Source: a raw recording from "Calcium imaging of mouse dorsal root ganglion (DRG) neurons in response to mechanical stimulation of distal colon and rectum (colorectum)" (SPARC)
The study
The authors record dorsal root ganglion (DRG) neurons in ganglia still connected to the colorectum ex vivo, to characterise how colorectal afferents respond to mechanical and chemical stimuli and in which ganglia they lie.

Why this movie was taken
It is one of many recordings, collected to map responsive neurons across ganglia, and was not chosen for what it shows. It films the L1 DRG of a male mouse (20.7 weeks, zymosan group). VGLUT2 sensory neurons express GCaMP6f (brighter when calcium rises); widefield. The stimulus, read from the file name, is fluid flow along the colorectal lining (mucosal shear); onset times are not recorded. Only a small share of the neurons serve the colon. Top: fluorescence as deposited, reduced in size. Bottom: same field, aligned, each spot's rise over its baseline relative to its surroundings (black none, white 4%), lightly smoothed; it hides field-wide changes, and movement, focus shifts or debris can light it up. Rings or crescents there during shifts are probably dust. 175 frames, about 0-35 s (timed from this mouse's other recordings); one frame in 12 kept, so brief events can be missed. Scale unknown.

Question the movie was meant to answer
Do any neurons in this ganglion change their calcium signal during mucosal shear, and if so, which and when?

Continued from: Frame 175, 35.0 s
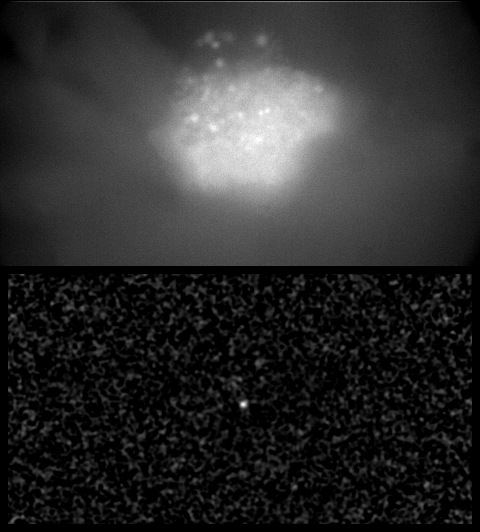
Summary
Sensory neurons in this L1 ganglion carry signals from body tissues, including the colorectum, to the spinal cord. Spikes reaching a soma admit calcium, which GCaMP6f reports; extrusion and buffering then return it towards rest. Most neurons showed no distinct change.

Seven somata changed clearly, each on its own schedule. The neuron just above the bright pair burst repeatedly: at 0-1.6 s, 2.6-7 s (4-5% above its surroundings, as strong as most later signals), 11-12.7 s and 32-35 s. An upper-margin neuron was already dimming at 0 s, then was active at 5-8, 8.6-10.3 and 24.9-31 s. A deeper neuron was raised from 4.4 s to beyond 8 s, and one beyond the bright pair at 16.3-19.7 s. The neuron between the central soma and left somata rose from about 20.1 s and stayed raised, with dips, to 35.0 s. One on the opposite flank rose and fell between 21.3 and 27.8 s. A companion at the upper margin burst weakly at 26 s and strongly at 30.5 s. Two fainter spots, near 4.8 and 9-10 s, remain provisional.

The ganglion repeatedly shifted or tilted (notably 7-8.4, 10.5-16.3 and 27.4-31.8 s), producing bands and crescents that were probably not calcium.

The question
Partly answered. Individual neurons do change calcium, early as well as late; all seven stay compact and fixed and keep courses unlike the movement patches. Nothing shows that shear caused any of them, because flow onset is unknown and no response is clearly synchronous. In this mouse's other recordings of the same ganglion, the neuron above the bright pair, the upper-margin neuron and the one beyond the pair are also active, in one shear and two probable distension runs. They probably fire whatever the stimulus. The neuron between the central soma and left somata is the best shear candidate: it starts to rise again near the end of the other shear run and stays flat in both distension runs. Two runs of each kind, without timing, cannot settle it. Kept frames may also miss brief responses.

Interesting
1. One neuron holds calcium high for over 14 s, with dips and full recoveries. Slow clearance alone would not recover, so repeated spiking is likely: a slowly adapting mucosal afferent or ongoing discharge. I am confident that the signal is sustained, but not of its cause. Timed flow on-off trials, with recording from its axon, would separate these.

2. Two neurons, the one above the bright pair and the upper-margin one, burst repeatedly here and in every other recording of this ganglion I compared. Ongoing activity, perhaps raised by inflammation, fits better than shear; in inflamed mouse paws, blocking the nerve with lidocaine silenced spontaneous calcium activity in ganglion somata (PMC11017743). Identity is highly likely. Full-rate tracking through a no-flow baseline, then with the peripheral nerve blocked, would test whether bursts arise in the ganglion.

3. The two upper-margin somata signal together twice, the same cell leading slightly each time (24.9 then 25.1 s; 29.0 then 29.8 s). Shared input, chance or local coupling could explain this; in other work, colonic inflammation increases gap-junction coupling among satellite glia (PMC4602093). Against coupling, the leader bursts near 7 and 9 s without the companion. Confidence is low. Repeated trials with gap-junction blockers, comparing zymosan with control mice, would test it.

